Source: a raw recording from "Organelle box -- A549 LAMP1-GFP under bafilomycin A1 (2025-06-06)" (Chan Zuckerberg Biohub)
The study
Live, uninfected A549 human lung adenocarcinoma cells, endogenously GFP-tagged at LAMP1 (a lysosome marker), were given bafilomycin A1 (5 or 50 nM), which blocks lysosomal acidification, or the vehicle DMSO. Each was given about 3 h or 20 h before imaging. Nine fields were filmed per condition, one well each; fields of one well may overlap and are not independent replicates.

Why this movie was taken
It is one field of the 5 nM, 20 h condition (well 02), not chosen for what it shows. The drug was added before the first frame, so there is no pre-treatment view. Four panels show the same field: top left LAMP1-GFP; top right brightfield, one plane; bottom left nuclear stain; bottom right merge, GFP green and nuclei magenta. Spinning-disk confocal, 0.349 µm per pixel. Only 4 frames, at 20, 21.65, 22.65 and 23.65 h after treatment, so cells can move, divide or detach unseen between them. GFP is a maximum projection that may not span the whole cell depth. Fluorescence is reduced in size, with gamma 0.7 and fixed contrast; the brightest parts can saturate. Bleaching, drift and focus are uncorrected.

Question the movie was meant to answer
What are the distribution and appearance of LAMP1-GFP, and the state of the cells, about 20 to 24 h after 5 nM bafilomycin A1, and do they change between frames?

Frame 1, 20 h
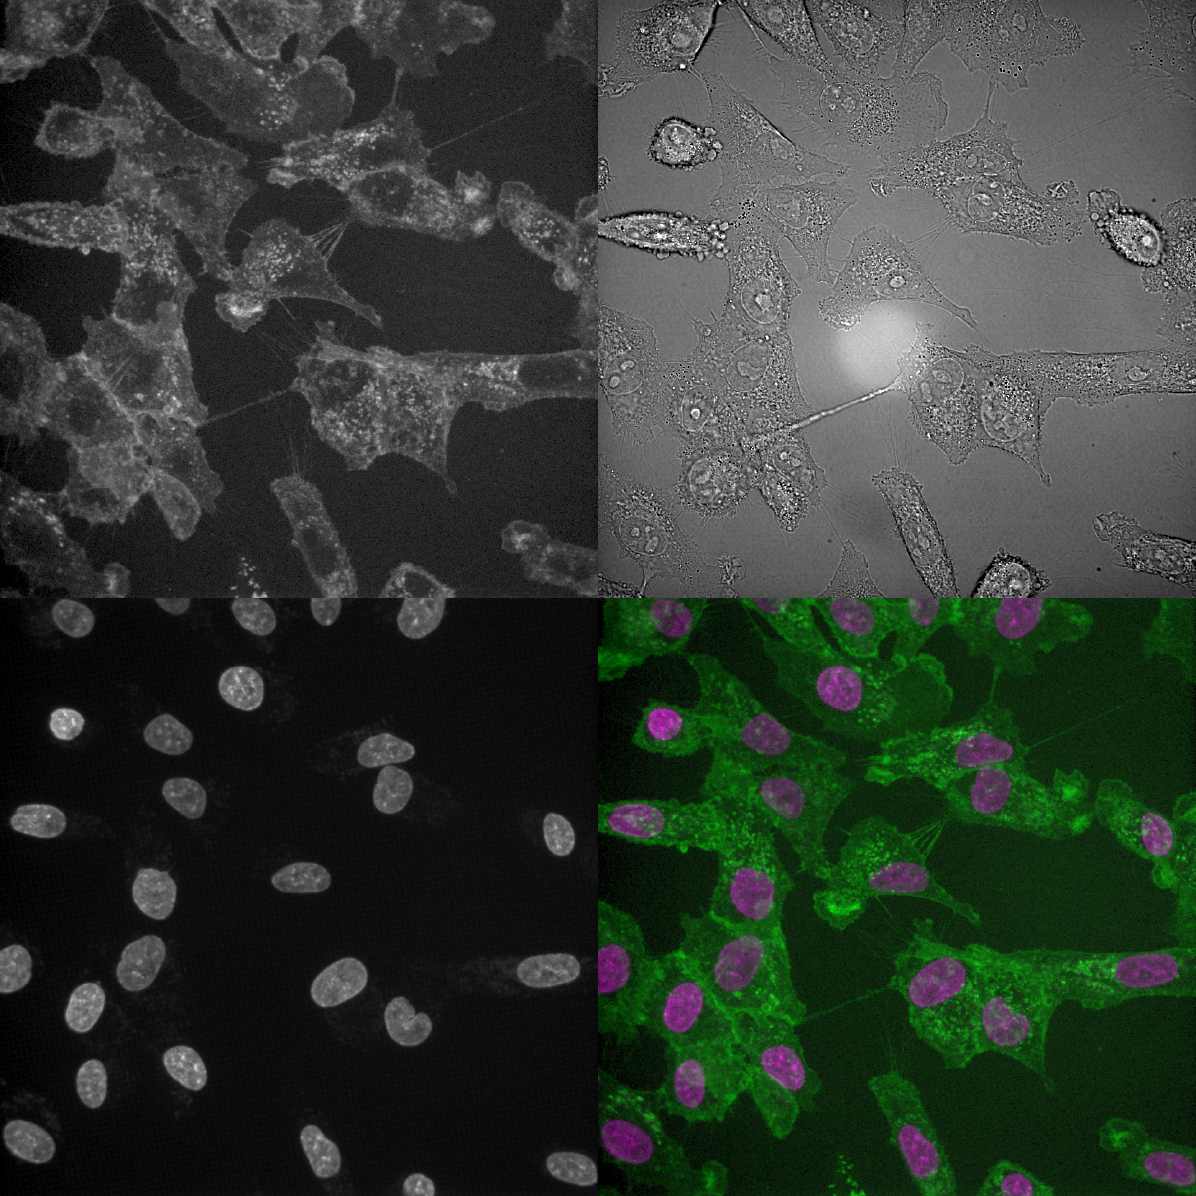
These A549 cells carry GFP on LAMP1, a heavily glycosylated protein of the late endosome and lysosome membrane. New LAMP1 leaves the Golgi and reaches lysosomes directly or, for the larger part, by way of the plasma membrane (PMC13193097). There the V-ATPase normally pumps in protons, letting hydrolases digest endocytic and autophagic cargo. Bafilomycin A1 blocks that pump; the experiment asks how 20 h of 5 nM drug leaves the lysosomes and cells.

Most cells are still attached and spread, with intact interphase nuclei, so there is no wholesale death. LAMP1 marks scattered cytoplasmic puncta, probably lysosomes and late endosomes, but also a diffuse haze, cell borders and thin fibres between cells. In vehicle fields from other wells the puncta are about twice as bright and usually packed beside the nucleus, over a slightly weaker haze; 3 h of 5 nM drug leaves puncta as bright as with vehicle, while 50 nM for 20 h looks much like this field. LAMP1 has therefore probably shifted, over a day of drug, from bright lysosomes toward haze and cell surface, perhaps by altered sorting or lysosome exocytosis, though with few fields and one well per condition. The granular cytoplasm in brightfield fits undigested vesicles but does not prove them.

A minority look stressed: one cell is rounded and blebbing around a small, bright, condensed nucleus, possibly early apoptosis, and two narrow cells and one at the field's edge bleb at their margins. One nucleus is deeply notched, a shape that alone does not indicate death. Acidity itself is not measured here.

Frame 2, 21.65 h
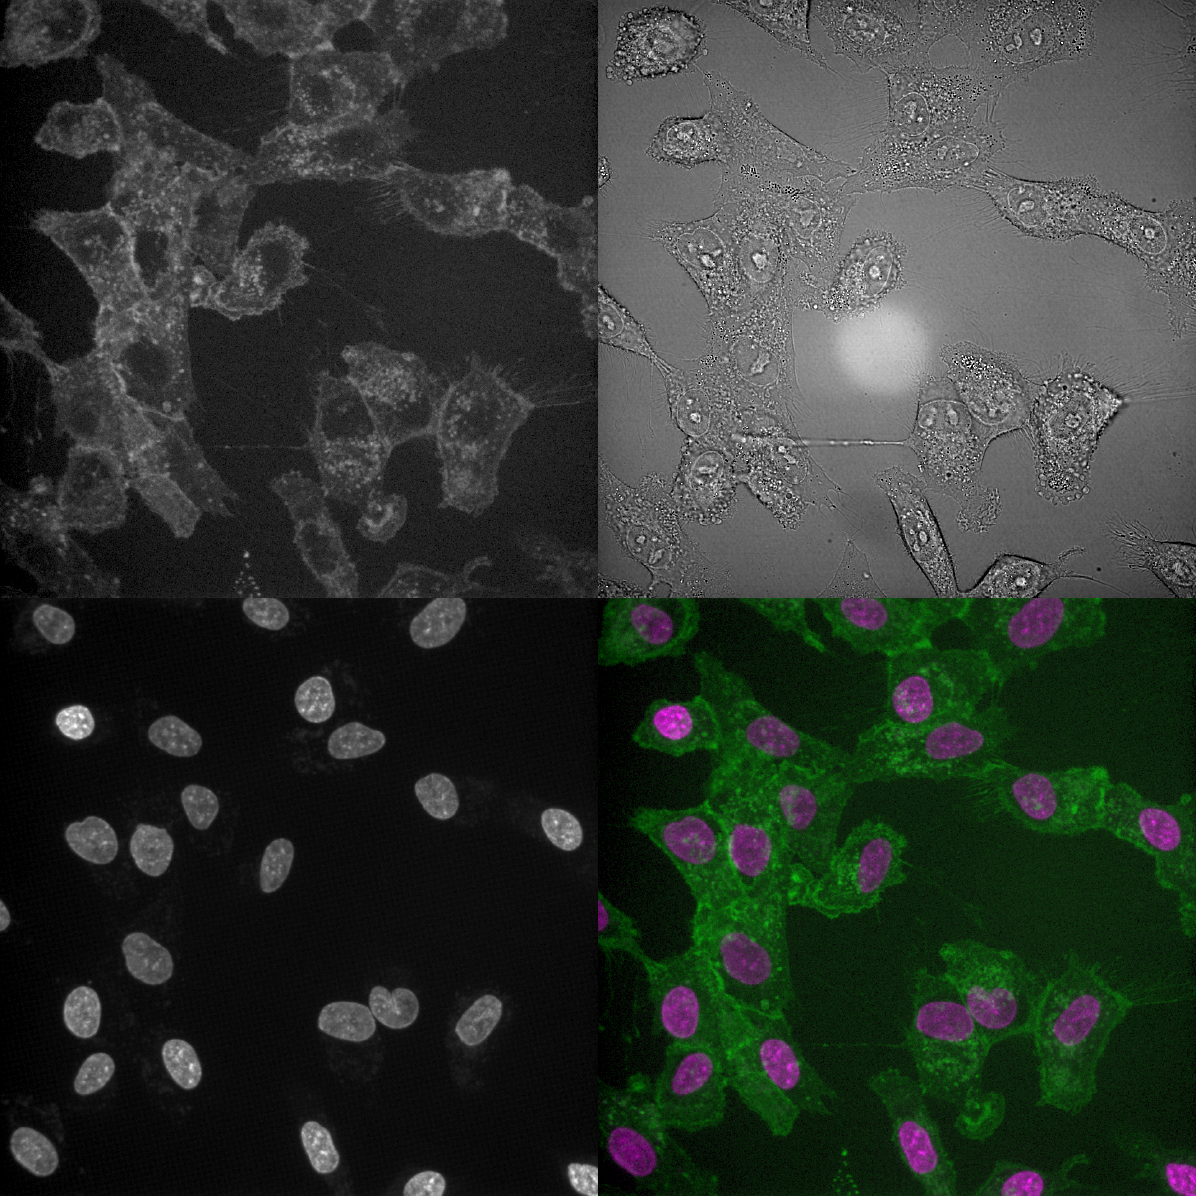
The cells are still actively remodelling and crawling, so 21 h or so of 5 nM drug has not stopped actin and adhesion turnover. The long cell beside the central cluster has withdrawn its far end and moved in toward its neighbours: its nucleus, some 53 µm from the notched one before, is now about 30 µm away. It still touches the cluster, blebs at its margin and leaves fine fibres on its outer side. The triangular central cell has drawn in and become more compact. A thick strand still spans the gap to the neighbouring cluster, perhaps a retraction fibre or intercellular bridge.

The earlier suspicion of apoptosis weakens: the cell with the small, bright nucleus is less rounded and its blebs have diminished, with no nuclear fragmentation. The two narrow blebbing cells, if correctly matched across the gap, have also spread. Another cell at the upper left is now rounded with surface blebs, so this rounding probably comes and goes with contractility. The notched nucleus persists in an attached cell, with LAMP1 puncta clustered on its cleft side.

LAMP1 remains in puncta, haze and cell borders. The puncta are about a quarter dimmer while the haze is almost unchanged. Puncta also dim faster than haze in vehicle fields, so neither lysosome loss nor a drug effect can be inferred.

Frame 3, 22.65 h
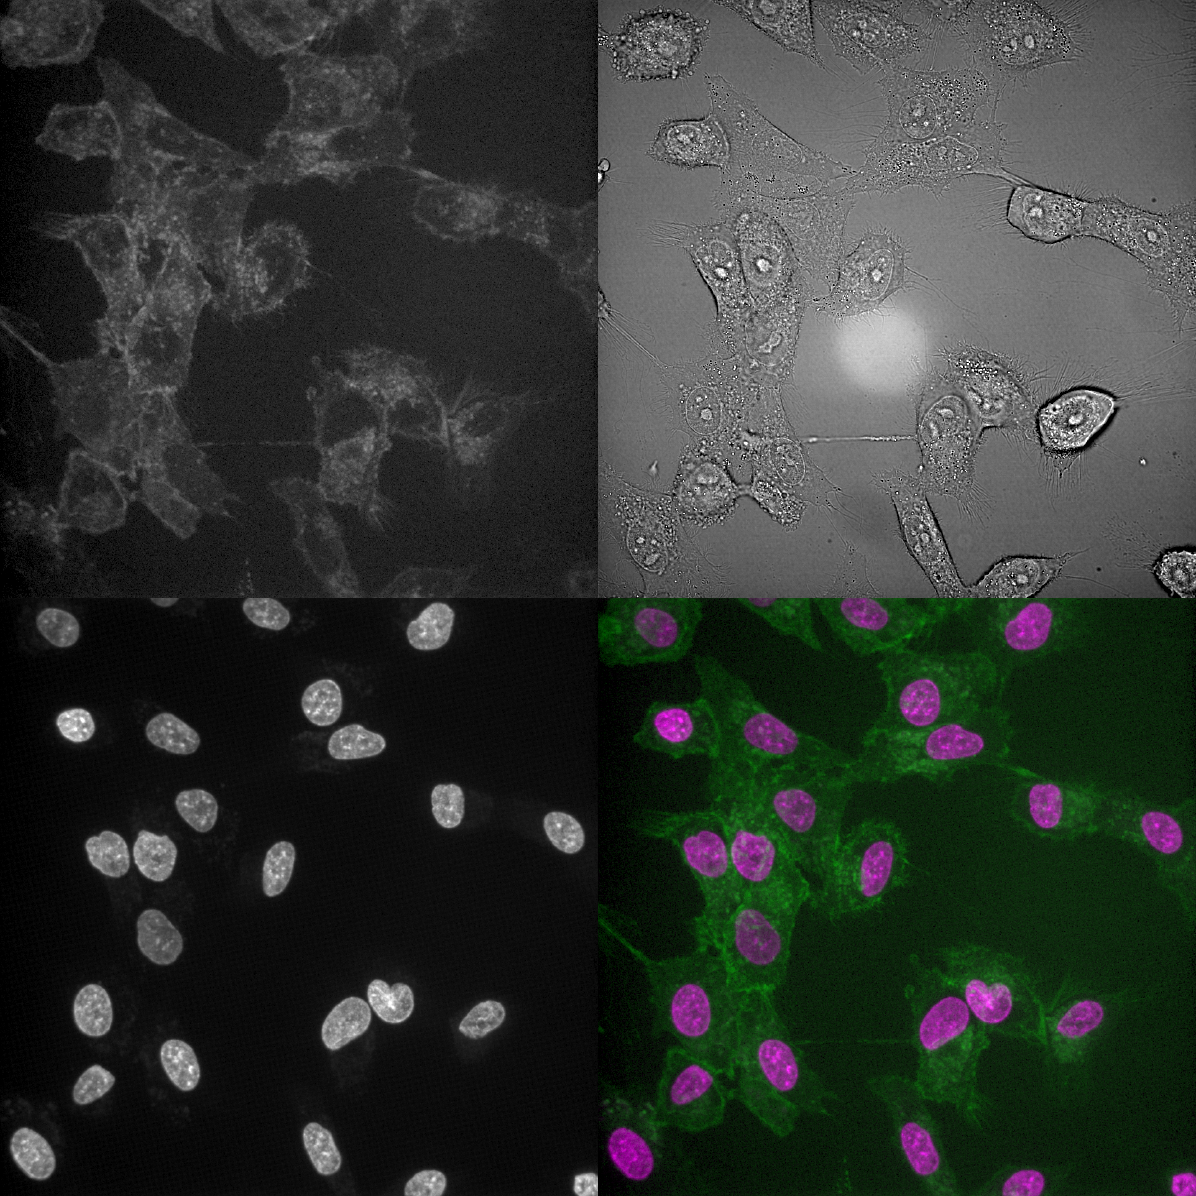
The cells keep changing shape by contracting and leaving adhesions behind. The long cell beside the central cluster has drawn its body into a compact, refractile oval that meets its neighbour along a LAMP1-marked border, with LAMP1-positive fibres fringing its former footprint, probably retraction fibres still anchored to the substrate. Its nucleus has shrunk in outline, from about 210 to 160 µm², but is intact with a visible nucleolus, so this is neither mitotic rounding nor clear apoptosis. Another cell at the lower right edge has rounded too, and the upper-right cell has pulled back, leaving a taut tether to its neighbour.

The cell with the small, bright nucleus stays attached without fragmenting, further weakening the apoptosis reading. The notched nucleus and long strand also persist, so both are stable over hours.

LAMP1 now marks borders and fibres more clearly than discrete puncta, which have dimmed further than the haze. Brightfield granules are as distinct as an hour earlier, so a focal shift is not evident. Nuclei look crisper mainly because they hold about 40% more stain signal, a rise also seen in vehicle fields. Dimming occurs with vehicle too, which fits bleaching at least in part; neither lysosome loss nor movement of LAMP1 to the surface can be concluded.

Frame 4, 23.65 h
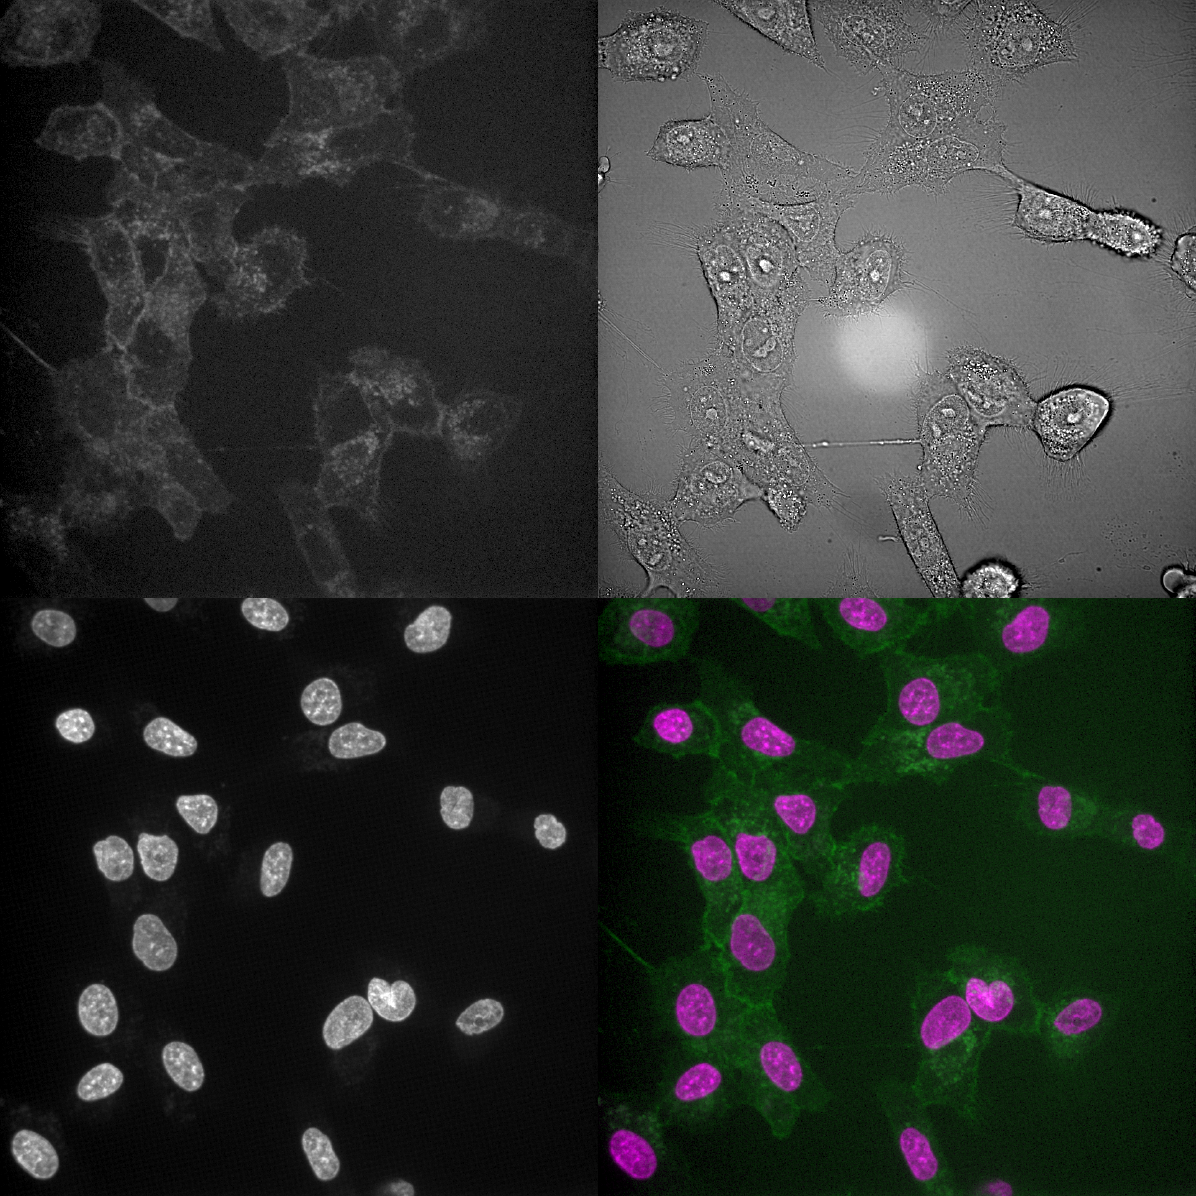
The cells keep contracting, each on its own schedule. The outer cell of the upper-right pair has pulled its long body into a short, refractile, granular form still joined to its partner. Its nucleus has shrunk in outline from about 170 to 115 µm² and is newly creased, probably because lost spreading tension lets the envelope fold, as when other epithelial cells are made to round up (PMC13650492); early condensation is possible, but it has not fragmented. A cell beyond it at the field's edge has rounded too, as has a previously spread cell at the lower edge, and the one at the lower-right corner now blebs, its nucleus no longer in view.

The compact cell beside the central cluster has lost most of its LAMP1-positive fringe, although retraction fibres around it remain in brightfield. It still abuts its neighbour along a LAMP1-marked border, so it has not detached. The small-bright-nucleus cell, notched nucleus and long strand persist.

LAMP1 puncta are dimmer again and stand no further above the haze than an hour ago. The brightest lie somewhat nearer the nuclei, about half within 5 µm, which could be inward movement or simply cell contraction. The shape changes need not come from bafilomycin: at this time nearly all cells in a vehicle field are rounded and blebbed, far worse than here, so handling or imaging stress is a possible cause.

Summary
LAMP1 reaches lysosomes from the Golgi, directly or by way of the plasma membrane. In a normal lysosome, the V-ATPase supplies the acidity needed for digestion, and bafilomycin blocks this pump. In this field the cells were still attached and motile nearly a day into 5 nM drug. At 20 h LAMP1 marked scattered puncta, a haze, cell borders and fine fibres, and a few cells were rounded or blebbing. By 21.65 h the suspected apoptotic cell had spread again, while an upper-left cell had rounded, and a long cell had drawn in toward the central cluster; the upper-left cell was partly flattened by 23.65 h. At 22.65 h the long cell was a compact oval with LAMP1-positive fibres over its former footprint. By 23.65 h one of the upper-right pair had shortened, its nucleus smaller and creased, and cells at the field's edges were rounded or blebbing. Contraction was therefore asynchronous and, in some cells, reversible. No nucleus visibly fragmented and no mitotic figure was evident, though both could fall between frames.

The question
LAMP1 lies in puncta, haze, borders and fibres throughout. At 20 h the puncta are about half as bright as in vehicle fields, where they usually pack beside the nucleus, and the haze is slightly stronger. Three hours of the same dose leaves puncta bright; 50 nM for 20 h resembles this field. Long treatment has therefore probably moved LAMP1 from bright lysosomes toward haze and surface, but only a few fields and one well per condition were compared. Between frames the puncta dim by more than half and the haze by about a quarter. Vehicle fields dim too, puncta faster than haze, so bleaching probably contributes and progressive lysosome loss is not shown. Brightfield detail gives no sign of a large focal shift. The brightest puncta lie slightly nearer nuclei late on, which contraction could explain. Most cells remain attached with intact nuclei; those rounded at 23.65 h have unknown fates. The 20 h vehicle field rounded and blebbed almost completely by 23.65 h, so contraction here cannot be put down to the drug. Acidity is not reported.

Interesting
1. The central cluster keeps a straight strand to the left-hand cells in all four frames, thick in brightfield but weakly LAMP1-positive. It could be a retraction fibre, a tunnelling nanotube or a persistent division bridge. I am confident it persists, but not of its identity. Actin, tubulin and midbody staining, plus dye transfer, would separate these.

2. Several cells at 20 h carry granular, LAMP1-rich lobes away from their nuclei, and another lies below the central cluster at 21.65 h but is gone an hour later. One nucleus-free lobe stays joined to a lower-left cell by a narrow neck through 23.65 h. Similar lobes occur with vehicle, so they need not be a drug effect. They may be retracting tails holding lysosomes, or cytoplasm about to be shed. I am moderately sure they are real. Minute-scale z-stacks with a membrane dye would show whether they are reabsorbed or shed.

3. The notched nucleus becomes more clearly bilobed, and from 21.65 h LAMP1 puncta gather on its cleft side and stay there. One possibility is that the centrosome and its microtubules indent the nucleus and gather lysosomes. That link is a guess here; centrosome and lamin labelling, with brief nocodazole, would test it.

